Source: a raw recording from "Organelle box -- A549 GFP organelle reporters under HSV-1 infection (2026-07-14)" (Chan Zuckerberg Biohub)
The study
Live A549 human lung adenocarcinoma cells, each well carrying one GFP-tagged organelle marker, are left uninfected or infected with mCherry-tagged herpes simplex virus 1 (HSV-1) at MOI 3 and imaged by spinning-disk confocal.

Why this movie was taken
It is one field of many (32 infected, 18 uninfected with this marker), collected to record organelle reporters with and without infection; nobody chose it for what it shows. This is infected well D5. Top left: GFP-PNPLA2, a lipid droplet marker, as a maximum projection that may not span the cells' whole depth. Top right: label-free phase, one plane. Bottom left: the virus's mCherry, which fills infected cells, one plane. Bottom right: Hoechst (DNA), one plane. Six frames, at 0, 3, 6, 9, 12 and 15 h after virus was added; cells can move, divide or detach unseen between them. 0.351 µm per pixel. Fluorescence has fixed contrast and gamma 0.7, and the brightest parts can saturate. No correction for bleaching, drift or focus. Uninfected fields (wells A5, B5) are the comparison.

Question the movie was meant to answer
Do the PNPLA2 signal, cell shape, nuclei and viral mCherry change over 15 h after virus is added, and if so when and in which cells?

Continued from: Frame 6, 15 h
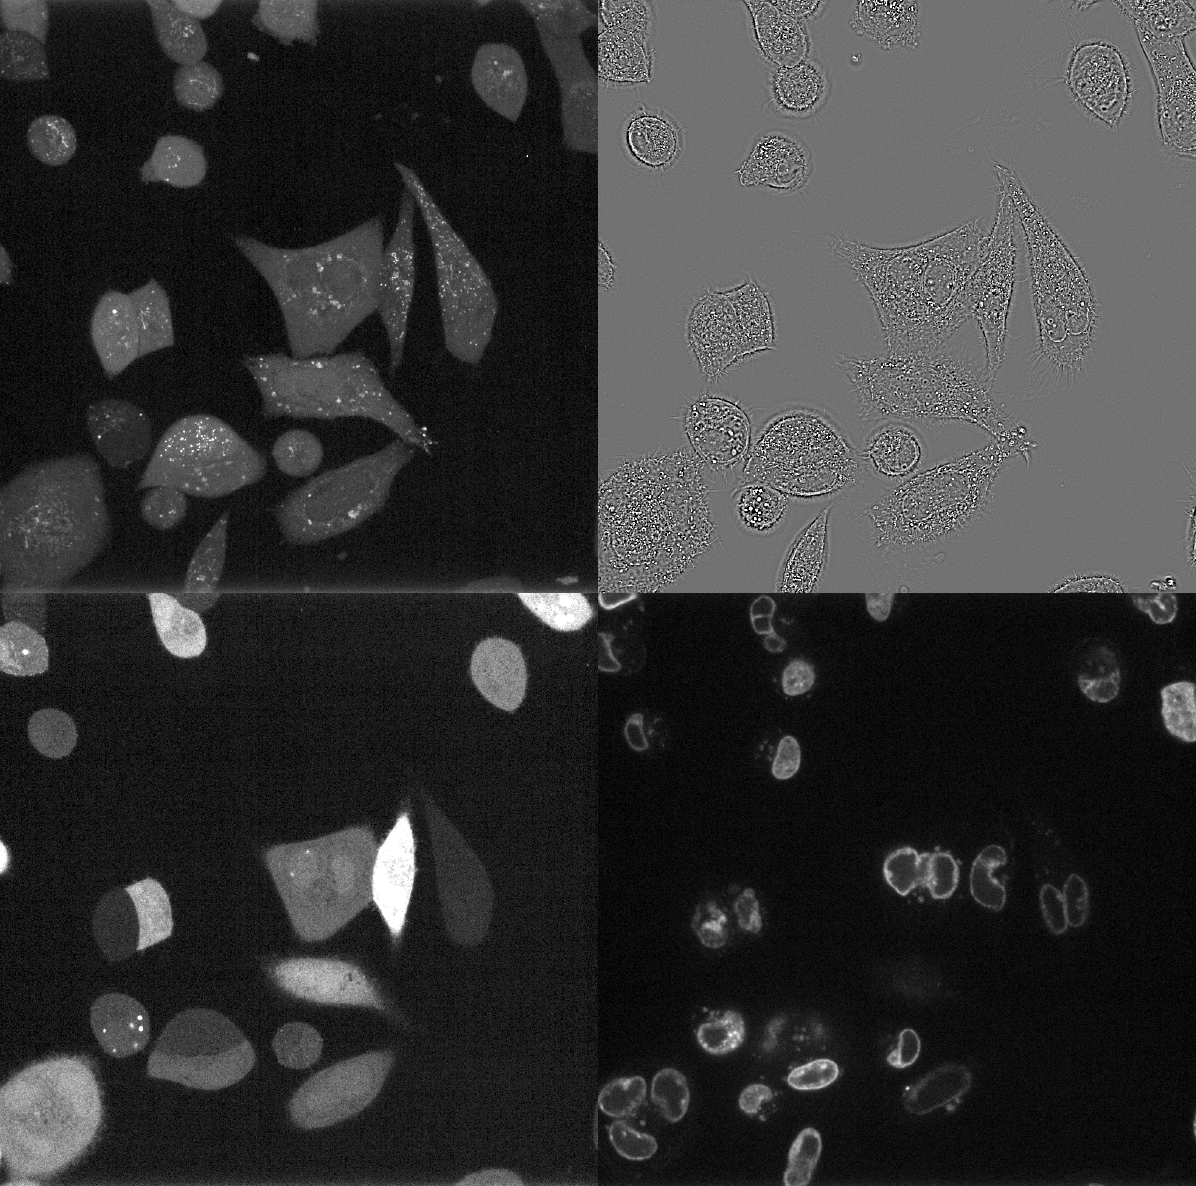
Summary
PNPLA2 starts lipolysis on lipid droplets, so its puncta report enzyme recruitment. HSV-1 uses the nucleus for gene expression and genome replication, and mCherry reports when each cell makes viral reporter protein. Through 3 h no cell reported infection, although cells rearranged, several lost bright puncta, and one probable prophase cell went on to yield likely daughters by 6 h. By 6 h the narrow spindle and trinucleate cells were clearly positive. Expression then spread unevenly: more cells switched on at 9 h, when the central cell was barely detectable; that cell and one daughter were clear by 12 h, and the right-hand cell by 15 h. Delayed expression, unequal dose or later spread could each explain the stagger.

In many reporting cells DNA came to outline the nuclear rim, consistent with replication compartments displacing chromatin. The island loosened, mostly between 3 and 9 h, as cells rounded or narrowed, and two neighbours probably fused. PNPLA2 puncta mostly became smaller and scattered, yet some cells regained them at 12–15 h. No reporting cell visibly lysed.

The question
Largely answered for this field. All four features change, but the uninfected fields separate them. mCherry is absent at 0 and 3 h, appears by 6 h in a minority and spreads through 15 h; four uninfected fields stay dark. Cell shape changes with exposure to virus: cell cover falls from 45% to 28% of this field, and from 70% to 36% in a second field of the same well, while it rises in all four uninfected fields. Within the field, shape tracks the reporter poorly: two rounded upper-left column cells show no clear mCherry at 15 h and the right-hand cell re-spread. DNA rimming also goes with infection: nuclei with rim brighter than core are 38% and 63% of those measured in the two infected fields at 15 h, against 0–17% in the uninfected ones. It appears in the spindle cell by 6 h, the syncytium from 9 h and the right-hand cell at 15 h. The trinucleate cell's rims preceded mCherry, and the bottom-edge cell is hollow from 6 h without ever reporting, so the reporter probably lags or misses some infected cells. PNPLA2 shows no field-wide effect of virus: by 15 h punctate signal per cell area falls 53% here and 42% in the second infected field, and 50–65% in uninfected ones; diffuse signal falls 26% and 10%, against 22–29%. Bleaching, medium or culture time can explain that decline. The late regain in individual cells could still be viral, but it follows no consistent course with mCherry. With so few fields this is a comparison, not a statistical test.

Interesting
1. The likely daughters differ strongly in mCherry at 12 and 15 h. Viral genomes may have been partitioned unequally at division, or one daughter infected later. In other work most dividing infected cells made no further viral reporter after mitosis [PMC5676043], so the bright daughter is notable. The difference is clear; lineage is probable. Continuous tracking with labelled viral genomes would test this.

2. The pair beside the spindle cell shares mCherry from 9 h, and its nuclei draw together by 12 h with coarse PNPLA2 puncta between them at 15 h, whereas other touching cells keep sharp mCherry borders. Selective fusion might pool and recluster droplets. I am fairly confident of fusion, less of reclustering. Membrane labelling, gB-deficient virus and a neutral-lipid dye would test both.

3. The round, vacuolated lower-left cell gains a few bright mCherry spots at 12–15 h over a rising diffuse signal. They could be lysosomes holding mCherry, engulfed infected material or viral assemblies. The spots are certain, their identity unknown. Lysosome and capsid co-labelling would separate these.

